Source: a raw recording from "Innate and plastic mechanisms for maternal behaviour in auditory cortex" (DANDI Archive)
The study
Mouse pups away from the nest emit ultrasonic distress calls, and virgin females can come to retrieve them while co-housed with a mother and litter. The authors imaged excitatory or inhibitory neurons in the auditory cortex of females while playing tones, pup calls, or calls morphed faster or slower, to ask how much call sensitivity is innate and how experience and oxytocin shape it.

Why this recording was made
It is one of many, made at several stages (naive baseline, around first retrieval, 24 h later). This virgin was tested for retrieval every 12 hours and imaged here 24 h after she first retrieved. Tempo-morphed calls (changed interval between syllables) were played; sound times are not stored. One grey two-photon panel in vivo shows a calcium indicator (type not recorded) in inhibitory neurons; a cell brightens as calcium rises with firing. The excerpt covers 58.62 s, about 0.26 s per frame, from raw frames 338-571 of 1220. A 5-frame (1.3 s) running mean and slight smoothing blur fast events; flickering grain is photon noise. Motion and bleaching are uncorrected, contrast is fixed, scale is unknown, and the picture may be rotated or mirrored. It was not chosen for its content and may be uneventful.

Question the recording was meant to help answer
Do inhibitory neurons change brightness while morphed calls are played, and if so which cells and when?

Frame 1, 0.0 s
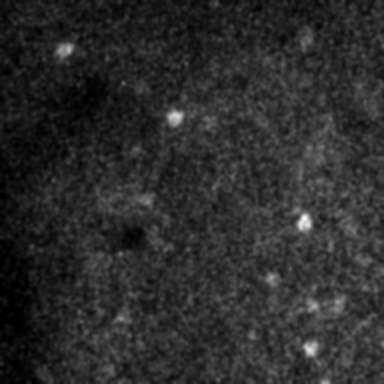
Inhibitory neurons in the auditory cortex of this virgin female, imaged a day after she first retrieved a pup, hold back and time the firing of neighbouring excitatory cells. Thalamic and local excitatory inputs drive them. When they spike, voltage-gated channels admit calcium, the indicator brightens, and the cells release GABA onto their targets. In other work, pairing oxytocin with pup calls weakens call-evoked inhibition and later rebalances it with excitation in excitatory neurons. Altering the interval between syllables asks whether these cells follow the natural call rhythm or accept faster and slower versions.

At this moment four compact somata stand out, widely spaced as expected for a sparse interneuron population. A looser group of dimmer bodies lies between two of them, and one thin streak nearby is probably a dendrite or axon. The faint haze around them is probably out-of-focus neurites plus background, and the dark gaps are probably blood vessels, which lack indicator.

One frame cannot show who is firing: a bright soma may have high calcium, more indicator, or simply sit better in the focal plane. Faint cells may be quiet but healthy. This is therefore a starting level, and only rises and falls from it will report activity.

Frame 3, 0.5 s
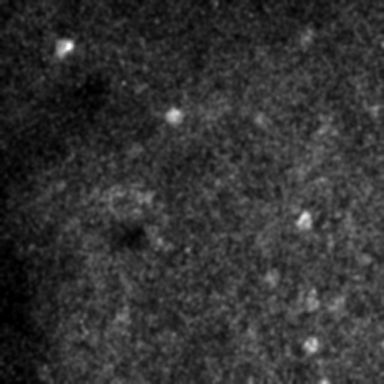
The inhibitory neurons show no clear shared somatic response in this half second, but the fine neurites around them may be gaining calcium. The soma at the far end of the field from the dim group brightens by about a third over both steps, while the soma beside that group dims by about a tenth and the other two are nearly steady. Spiking in one interneuron while its neighbours stay quiet could produce this, since these cells can differ in sound tuning and input. The diffuse haze rises at the same time across most of the field, as it would if many dendrites and axons took up calcium together.

Brain movement is at least as good an explanation for now. All four somata shift together by a fraction of a cell width, and the thin neurite fades at the same time, suggesting that the tissue also moved slightly in depth. The soma beyond the dim group now looks ring-like, probably because the focal plane cuts through its nucleus, from which many calcium indicators are excluded. If the brightening cell keeps rising, or decays over a second or so once the tissue is still, firing becomes the likelier cause.

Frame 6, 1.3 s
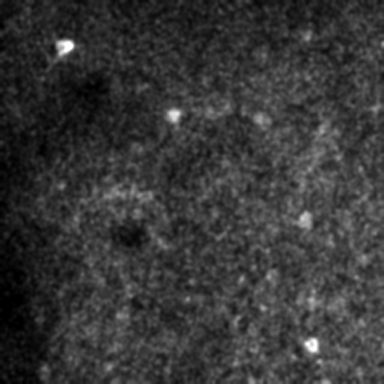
Two inhibitory neurons at opposite ends of the field now brighten together. The soma far from the dim group keeps rising although the tissue is nearly still sideways, as the earlier note said would favour firing. The soma on the other side of the dim group, which had been steady, climbs by about a third through each step. Its brightening rim surrounds a darker centre, as expected if calcium-bound indicator fills the cytoplasm around an excluded nucleus. The haze across the whole field also peaks, so calcium may be entering many fine neurites at once. Shared sound-driven or arousal-related input could produce all of this, but without sound times neither cell can be called a response to pup calls.

A depth shift remains a serious rival, and shifts of several microns are common in behaving mice (PMC7318612). The soma across the dim group from that cell fades steadily, the dim bodies lose contrast against the brighter haze, and fine streaks sharpen nearby, as if a new plane were entering focus. A thin process now shows below the far soma; either focus or calcium in a dendrite could reveal it. The fourth soma changes little.

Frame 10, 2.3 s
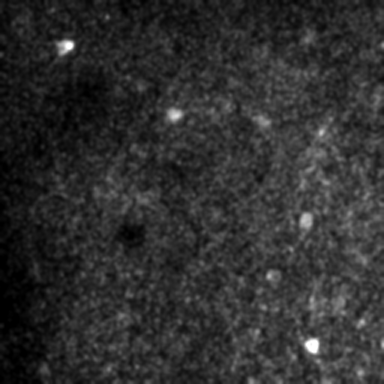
The two cells that brightened together now part, and the far soma begins a decay. It peaks near 1.3 s and has lost much of its rise by 2.3 s while its process fades, as expected if spiking stops and calcium is pumped out. The soma beyond the dim group instead keeps climbing until about 2 s, loses its dark centre and becomes evenly bright. A further calcium rise, helped by display clipping, could fill it; so could a focal plane leaving the nucleus for indicator-filled cytoplasm.

The haze falls across the whole field as the far soma does, which fits a brief shared calcium rise in many fine neurites. A narrowing dark vessel profile and one dim body sharpening into a small ring favour some change of plane as well. Across the dim group, the soma that had been fading stays at its dimmed level, with a crisper outline and a faint process below it. The fourth soma softens and dims a little.

Sideways position changes very little here, so lateral movement explains little of this. No sound response can be assigned.

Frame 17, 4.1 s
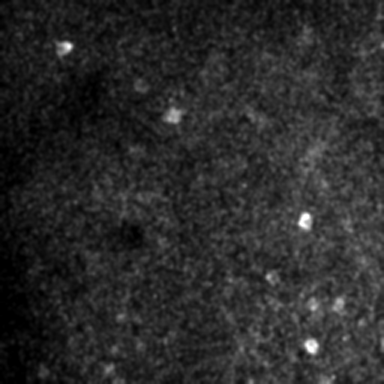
One inhibitory neuron, the soma on the near side of the dim group, now gives a strong candidate firing event. It dims until about 3.1 s, then climbs steeply through 4.1 s as its even disc becomes a bright, notched rim around a darker centre. A burst of spikes would raise cytoplasmic calcium this way, and the running mean means the true rise could be faster.

Depth movement probably contributes, however. The process below this soma disappears as the soma brightens, whereas calcium would be expected to light both. In the same second two dim bodies tighten into compact somata, another faint one emerges near the fourth soma, and the fine neurite streak blurs away, all suggesting a new plane.

The other large cells do not share the rise. The far soma has fallen smoothly to near its starting level less than three seconds after its peak, a course that suits a calcium transient, though the changing plane may speed it. The fourth broadens, roughens and dims. The soma beyond the dim group stays bright until about 3.6 s, then drops and regains a hint of its dark centre. A decay in the newly bright cell while its neighbours stay sharp would favour firing.

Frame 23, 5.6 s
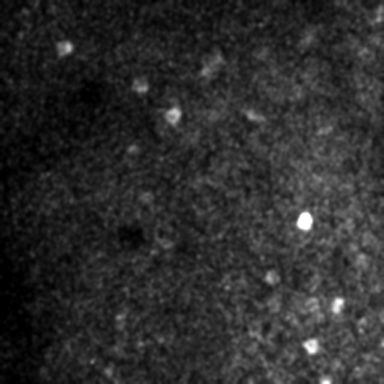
The soma on the near side of the dim group holds and extends its rise instead of decaying. Its darker centre fills by about 4.9 s and the bright body then broadens slightly through 5.6 s. Continued spiking could sustain cytoplasmic calcium this way, with slow indicator decay adding to it, but the display is clipped here, so the peak cannot be read.

One cell in the dim group also brightens, mostly by 4.9 s, while its immediate neighbour fades into a faint, broken ring. Two interneurons firing together could do this, perhaps through shared input, yet the opposite change next door also fits a new optical plane.

Depth drift clearly continues. The fourth soma gains a dark centre and crisp rim, the small body near it and an elongated process sharpen, and another soma appears at the field's edge. The far soma dims. Firing remains plausible for the brightest cell, but the decay-with-sharp-neighbours test is still unmet.

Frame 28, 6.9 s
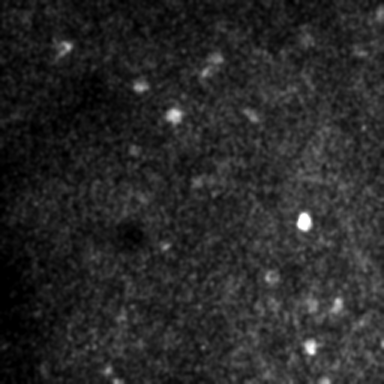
The bright soma on the near side of the dim group stays at the display limit, with its outline narrowing slightly by 6.9 s. Its calcium may still be high from continued spiking or slow indicator decay, or may be falling unseen above the clip; heavy indicator loading would look similar.

The dim-group cell that had brightened with it now fades, mostly after 6.4 s. That could be calcium being pumped out after a brief burst, and the two cells' separate courses weaken the idea of one shared input. This only partly meets the decay test, because the nearest small soma stays distinct but opens into a ring, as if the plane now cuts its nucleus.

Depth drift therefore remains the simplest common cause. The fourth soma and the one beyond the dim group lose their dark centres, the far soma becomes a hooked fragment, and a pair of faint bodies near the fourth separates more clearly. Background haze also falls around the dim group. No call response can be assigned.

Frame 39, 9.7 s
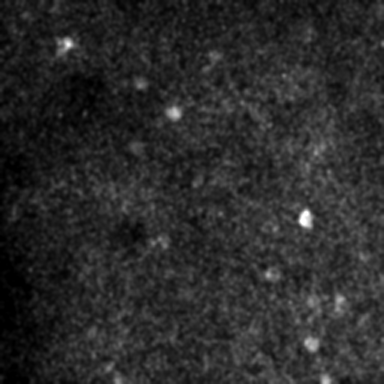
The brightest inhibitory neuron, on the near side of the dim group, now shows a clear start of decline. It sags slightly near 7.5 s, swells again by 8.4 s, then loses part of its bright area and one flank by 9.7 s. Falling calcium as spiking slows could do this, but the whole tissue slides sideways by a small fraction of a cell width between about 8.7 and 9.7 s, so movement may cause much of this last drop. Several seconds near ceiling is long for a single brief burst, so sustained firing, heavy indicator loading or focus fits better.

Two other cells share the small second swelling: the soma at the field's edge brightens by about half and falls back within three seconds, and the brighter dim-group cell rises and falls with it. Shared drive to these interneurons is plausible, because the tissue is still steady when they peak.

The soma beyond the dim group dims mainly from 7.9 to 9.2 s, passing through a ring as if the plane crossed its nucleus; falling calcium may add to this. The fourth soma and its small neighbours weaken gradually. The far soma fills out and brightens during the sideways shift, so tissue movement may explain that late rise.

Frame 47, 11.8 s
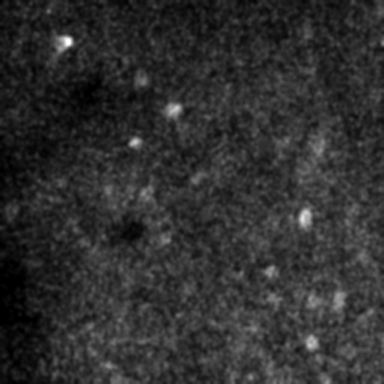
The bright inhibitory neuron on the near side of the dim group keeps declining until about 11.3 s, and a darker centre re-emerges within its rim from about 10.5 s. Slowing spikes and calcium extrusion could produce this, with the nuclear hollow showing again as the signal drops below the display limit. The fall follows directly on the sideways slide of the tissue just before 9.7 s, and a smaller slide follows near 11 s, so movement cannot be separated from calcium here. The soma beyond the dim group stays compact, which argues against general defocus, but the nearest dim-group cell fades and then sharpens again.

A previously faint body between the fourth soma and the dark vessel becomes compact and bright from about 11 s, roughly doubling within a second. A spike burst is possible, and entry into the focal plane is also likely: an elongated process reappears and the vessel profile darkens at the same time. The far soma and its process had already begun to brighten during the earlier slide and stay bright, while the fourth soma had already broadened. This points to no single shared response.

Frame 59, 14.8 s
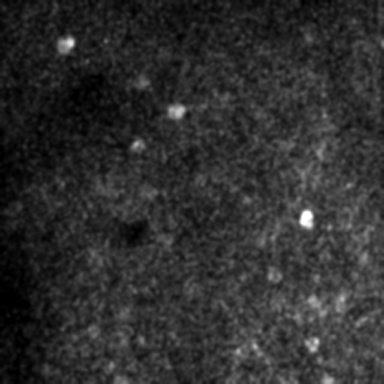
The inhibitory neuron on the near side of the dim group rises again, about nine seconds after its first climb. Its hollow rim fills between 11.8 and 12.8 s and part of it reaches the display limit by about 13.3 s. Renewed spiking and calcium entry fit better here than at the first rise, because the tissue is nearly still sideways and most of this climb comes while the far soma and fourth soma fall slightly. The dim-group pair sharpens slightly at 12.3 s, however, so a small focus shift cannot be excluded. The cell then dips by about a tenth near 14.3 s, with its interior mottled, and recovers by 14.8 s, as if spiking briefly slackened.

The body beside the vessel gives a second candidate transient. It peaks at 12.5-13.3 s and then decays smoothly to a crescent while its sideways position holds, as calcium extrusion would produce, although a slow change of depth could mimic it.

From about 13.8 s the nearest dim-group cell and the soma beyond the group open into rings with little change in overall brightness, and the far soma rounds out and loses its process. These are probably optical or grain effects. A repeated rise in one cell suggests intermittent drive, but cannot be tied to calls.

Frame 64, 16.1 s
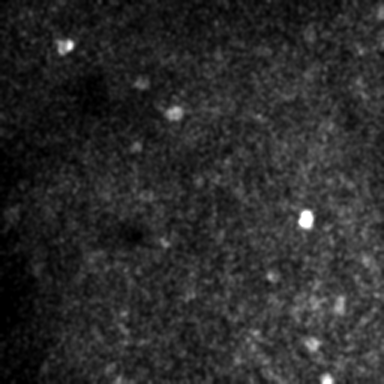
The repeatedly active inhibitory neuron on the near side of the dim group climbs a second step and holds at ceiling. Its remaining notch fills by about 15.1 s and the clipped area widens, so calcium is not visibly decaying and may still be rising. Ongoing spiking would do this, with entry outpacing extrusion, although a plane nearer the middle of the cell could also enlarge it.

A soma at the field's edge, beyond the group, brightens by nearly half over the same time. It lies so close to the border that movement matters, but the tissue is drifting in the direction that would carry it out of view, so firing is the better reading. Two interneurons may therefore be sharing drive.

The other cells diverge in ways that suit a depth change. The body beside the vessel keeps fading, which could equally continue its calcium decay, a curved streak near the group disappears, and a fine process by the vessel sharpens. The background also comes to resemble the plane seen during this neuron's first long plateau, so return to a favourable depth may help it.

The far soma brightens briefly, mainly on one flank, which points to focus or a second overlapping structure. No population-wide response appears.

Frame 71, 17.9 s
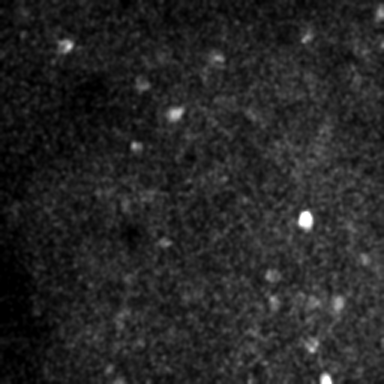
The brightest inhibitory neuron keeps its high signal, peaks at about 17.2 s and then begins to soften by 17.9 s. Continued spiking remains plausible for the plateau, with calcium entry just starting to lose to extrusion at its end, though the display clip hides the true course. The soma at the field's edge peaks within the same half second, after climbing alongside it for two seconds, which strengthens the case for shared drive to these two cells.

Between 16.9 and 17.7 s, several other cells change almost together. Two faint bodies emerge across the field from the dim group, the body between the fourth soma and the vessel becomes compact again, and a small soma appears within the dim group. A sound-driven or arousal-related input could recruit scattered interneurons like this. A depth shift fits at least as well, because the haze around the dim group falls as its cells become distinct, whereas calcium rising in many cells and neurites would probably raise it. The nearest dim-group cell also spreads into a pale disc, the fourth soma becomes lopsided, and a thin process within the group shows briefly before fading. The far soma dims slightly. The newly visible cells were probably present but faint or out of plane.

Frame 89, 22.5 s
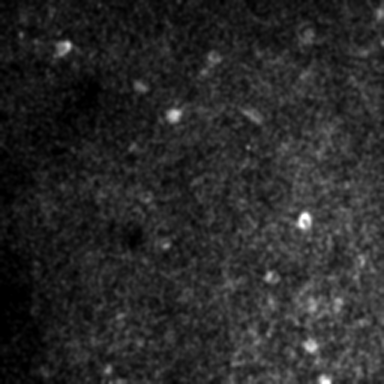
The brightest inhibitory neuron, on the near side of the dim group, finally shows a sustained decline. It steps down near 18.2 s, holds a lower level until about 19.7 s, then falls below the display limit and is dimmest near 21.8 s. Fewer spikes, with calcium extrusion outpacing entry, would do this over several seconds. The nearest dim-group cell, the soma beyond the group and the far soma all brighten while this happens, so general loss of focus or light cannot explain the fall and the decay test is largely met. The plane may still move: the body between the fourth soma and the vessel fades, and the far soma briefly shows a tapering process. The edge soma declines alongside the bright neuron, reaching about half its peak by 21.2 s.

By 22.5 s the bright neuron rebounds as a strong rim around a dark centre. The edge soma recovers at the same moment, the soma beyond the group brightens, and haze rises around the dim group but not in the opposite half of the field. Shared drive to these cells and nearby neurites could explain this, and the local haze argues against a change in illumination. The elongated process near the fourth soma sharpens too, so a local focus change remains a rival. Neither change can be assigned to a call.

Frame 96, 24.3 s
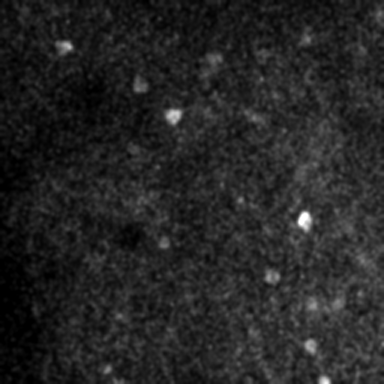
The inhibitory neuron on the near side of the dim group completes a third rise, about ten seconds after its second. Its dark centre fills between 22.5 and 23.3 s, then it stays close to the display limit, sagging slightly by 24.3 s. Renewed spiking and calcium entry remain plausible. The spacing invites a guess at repeated sound-driven input, but three rises without sound times cannot separate that from spontaneous activity or slow tissue movement.

The companions of this rise decay sooner. The soma beyond the group peaks at 23.0 s and loses about a quarter of its brightness by 24.3 s, the edge soma falls by about a fifth, and the haze around the dim group drops. A short shared input followed by longer firing in the bright neuron would give this order.

The fourth soma becomes a broad, brighter wedge, and its small neighbour climbs with the bright neuron to 23.3 s and gains a tapering top, perhaps the base of a dendrite. The elongated process blurs, so the plane may shift a little, but the somata hardly move sideways. The bright neuron's filling begins before these shape changes, which favours calcium.

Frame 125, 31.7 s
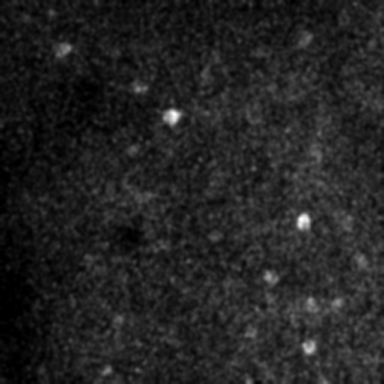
The inhibitory neuron on the near side of the dim group sags to about 25.3 s, partly recovers by 26.9 s, drops sharply by 28.2 s, then returns to the display limit by 29.7 s. A pause in firing followed by renewed calcium entry could do this. The fourth soma's small neighbour nearly vanishes and then brightens almost in step, and the fourth soma dips weakly. The dim-group pair also turns ragged at the low point, which allows a brief focus excursion. But the soma beyond the group and the nearest dim-group cell hold their brightness, the somata barely move and the background pattern persists, so a pause shared by a few cells is the better reading.

Both cells then decline slowly; by 31.7 s an arched rim surrounds a dimmer lower part of the bright neuron. Falling calcium or a plane crossing the nucleus could each expose that hollow.

The fourth soma becomes rounder and gains about a fifth in brightness by 30-31 s, while the far soma dims before 25 s and stays low. The edge soma almost disappears after 29.2 s. A slight slide toward the border contributes, but it is a small fraction of a cell width, so reduced activity may contribute too.

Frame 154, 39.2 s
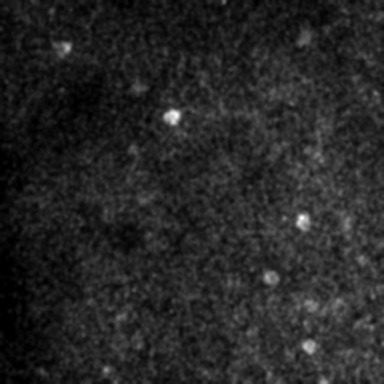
The repeatedly bright inhibitory neuron, on the near side of the dim group, spends most of this interval at lower signal, probably because it fires less. It flickers between 31.7 and 33 s, rises briefly to a strong rim around a darker centre near 34 s, then drops by 35.3 s and is dimmest near 35.8 s, staying subdued through 37.9 s. The edge soma brightens and fades with the brief peak near 34 s, so the two cells may again share input. The nearest dim-group neighbour remains distinct as a clear ring, the soma beyond the group keeps its brightness, and the somata hardly move, so neither loss of focus nor dimmer light explains the fall. Fewer spikes, with extrusion outpacing calcium entry, could.

The fourth soma behaves differently. It stays bright and makes its own small rise and fall, peaking at about 38.5 s while the bright neuron is still low. Calcium from a separate burst would do this. Its small neighbour fades steadily, mostly by 33.5 s.

By 39.2 s the bright neuron begins to recover, mainly on one side, while the dim-group pair blurs; this is weak evidence for renewed firing. These separate courses show no population response, and none can be tied to a call.

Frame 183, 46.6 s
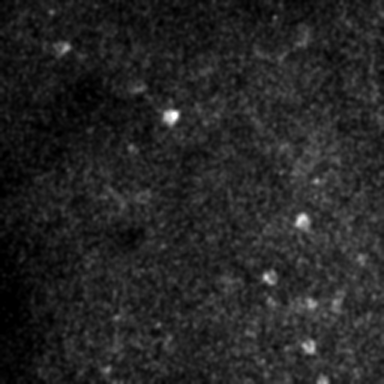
No inhibitory neuron gives a clear new firing event through most of this interval. The neuron on the near side of the dim group completes its lopsided recovery by about 42 s, then wavers and ends slightly softer, with its lower part dimmer. Modest continued spiking could hold its calcium up, but swings this small match the flicker between neighbouring frames. Calcium spreading through the cytoplasm should also light the whole rim, so the persistent one-sidedness suggests an oblique optical cut.

Near 41.5 s the nearest dim-group cell and the soma beyond the group smear and dim by about a tenth, then recover by 43.0 s. Brief tissue movement could do this, though so small a change is close to the grain. By 46.6 s a thin, curved process sharpens beside the faint soma across the field, and another near the vessel. These are probably dendrites, faint enough to come and go with focus and noise.

The fourth soma holds below or just at the display limit and begins to climb after 46 s, while the far soma changes little. The edge soma fades and then returns after about 44 s, although the tissue has not slid back to favour it, so its return suggests renewed calcium. No shared call response appears.

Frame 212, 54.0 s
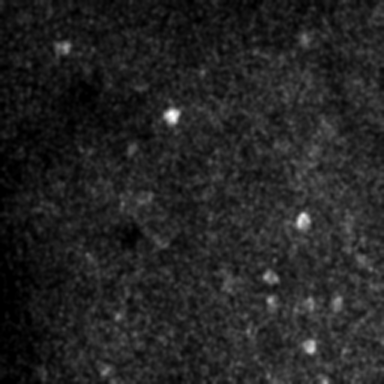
Several inhibitory neurons brighten and fade together here, the clearest shared event since the opening seconds. The neuron on the near side of the dim group leaves a low level near 47.6 s, reaches the display limit by 49.4 s, holds until about 51.2 s, then falls by 52.5 s. The fourth soma climbs earlier and more gradually, peaks at about 51 s and falls back by about a fifth at 52.5 s. Its small neighbour doubles almost in step with the near-side neuron and fades sooner. The haze across the field rises before them, to about 49 s, as if many fine neurites were also taking up calcium.

Shared sound-driven or arousal-related input would fit this, with spiking in some cells and none in others, followed by calcium extrusion. The nearest dim-group cell and the soma beyond the group stay nearly level, and the somata barely move. That argues against a change in illumination or a large depth shift, though a small tilt of the tissue cannot be excluded.

Near 53.8 s another member of the dim group becomes compact and briefly bright, after the others have fallen; a separate burst or a new plane could reveal it. The curved process is gone. No call can be assigned without sound times.

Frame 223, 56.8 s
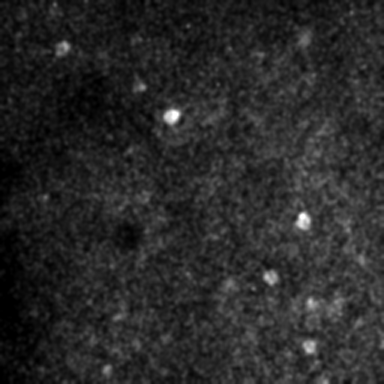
A second shared rise probably begins at the end of this interval. The inhibitory neuron on the near side of the dim group softens until about 55.5 s, shows an arched, then notched, rim at 55.8-56.3 s, and brightens into a compact body by 56.8 s. From about 56 s the fourth soma brightens by roughly a sixth, its small neighbour regains a tapering top and climbs by about half, and the haze rises across the field. Spiking in several cells and calcium entry into many neurites could produce this together, through sound or a change in arousal.

The nearest dim-group cell rises earlier and more slowly, by about a third from 54.0 to 56.3 s, ending mottled. That earlier start suggests its own activity or a gradual change of focus. The small cell below it fades by 55.3 s, another group member becomes compact as the next spreads into haze, and the far soma hardly changes, so not every cell joins.

The soma beyond the group stays nearly level and the somata do not slide, which makes a change in light or sideways movement unlikely. A small depth change is still possible. The rise is not yet followed by a decay, and no change can be assigned to a call.

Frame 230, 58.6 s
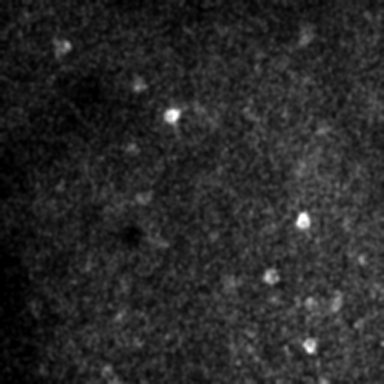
The shared rise peaks and starts to fall as the excerpt ends. The inhibitory neuron on the near side of the dim group fills to the display limit by 57.6 s, then a faint hollow reopens in its lower part by 58.4-58.6 s. The fourth soma peaks a little earlier, near 57.3 s, and is dimmer at 58.1 s, and its small neighbour crests at about the same time. A diffuse member of the dim group condenses into a bright, elongated body, peaking at 57.9 s and softening afterwards. A short burst of spikes in several cells, with calcium extrusion just beginning, fits this course.

The haze falls before the elongated body peaks and its paired cell dims, so a new plane may help reveal that body. The fourth soma gains a thin process below it and the far soma turns lopsided, but the somata hardly move and the soma beyond the group changes only in the last frame. Shared drive is therefore at least as likely as focus.

Across the excerpt, the near-side neuron remains the best candidate for repeated firing, and the fourth soma and its small neighbour join it near 50 and 57 s. These are partial, not population-wide, responses. Without sound times none reveals call-tempo tuning.

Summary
Inhibitory neurons in auditory cortex turn excitatory input into spikes, and their GABA limits and times the firing of neighbouring cells. Spiking admits calcium, which brightens the indicator; extrusion then dims it over a second or more. The far soma and the soma beyond the dim group rise and fall in the first seconds, as haze peaks across the field. The neuron on the near side of the dim group then gives the best evidence of repeated firing. It climbs from about 3.1 s, declines over 9-11.5 s, rises again from 11.8 s to a peak near 17 s and falls to 21.8 s. It refills by 23.3 s, dips near 28.2 s, is subdued at 35.3-37.9 s, and rises and falls at 48-52.5 s. A last rise near 57.6 s is cut short. The fourth soma brightens slowly from about 25 s and shares the rises near 50 and 57 s, as do its small neighbour and the haze. Tissue shifts mainly before about 20 s; later the background pattern stays largely stable, so movement explains less.

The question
This movie answers the question only partly. Inhibitory neurons do change brightness during the session. The near-side neuron's rise shows from 3.1 to 5.6 s, its decline at 18-21.8 s while three other cells brighten, and a briefer rise and fall at 48-52.5 s. Near 50 and 57 s the fourth soma, its small neighbour and the surrounding haze rise with it, while the soma beyond the dim group stays nearly level; this is partial shared activity, not a population-wide response. Depth movement could still shape any single change. Whether any change follows a morphed call, or differs with tempo, is not answered at all: sound times are missing. One recording also cannot show an effect of retrieval experience.

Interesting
1. The near-side neuron and the fourth soma's small neighbour, more than half the field apart, rise and fall together (correlation 0.72), and do so again in two other recordings of the same field (0.78 and 0.76). Common input is likely. Gap junctions do couple cortical interneurons, even across types (PMC5511827), but the separation makes direct coupling less likely, and shared depth movement remains possible. Confidence is moderate in the pairing, low on cause. Volumetric imaging with a calcium-insensitive fluorophore would test it.

2. Near 50 and 57 s several cells and the haze rise together. A sound or a change in arousal could drive this; in other work arousal shifts change overall activity in auditory cortex only subtly (PMC10216262). Confidence is moderate that the signals rose, low on cause. Sound times with pupil and running measurements would separate these.

3. The brightest neuron stays high for several seconds twice, from about 5 to 9 s and 15 to 18 s. The background looks alike in the two periods, so a favourable depth may add to persistent firing or heavy indicator loading. Confidence is low on cause. Cell-attached recording during unclipped imaging, then subtype staining, would test this.

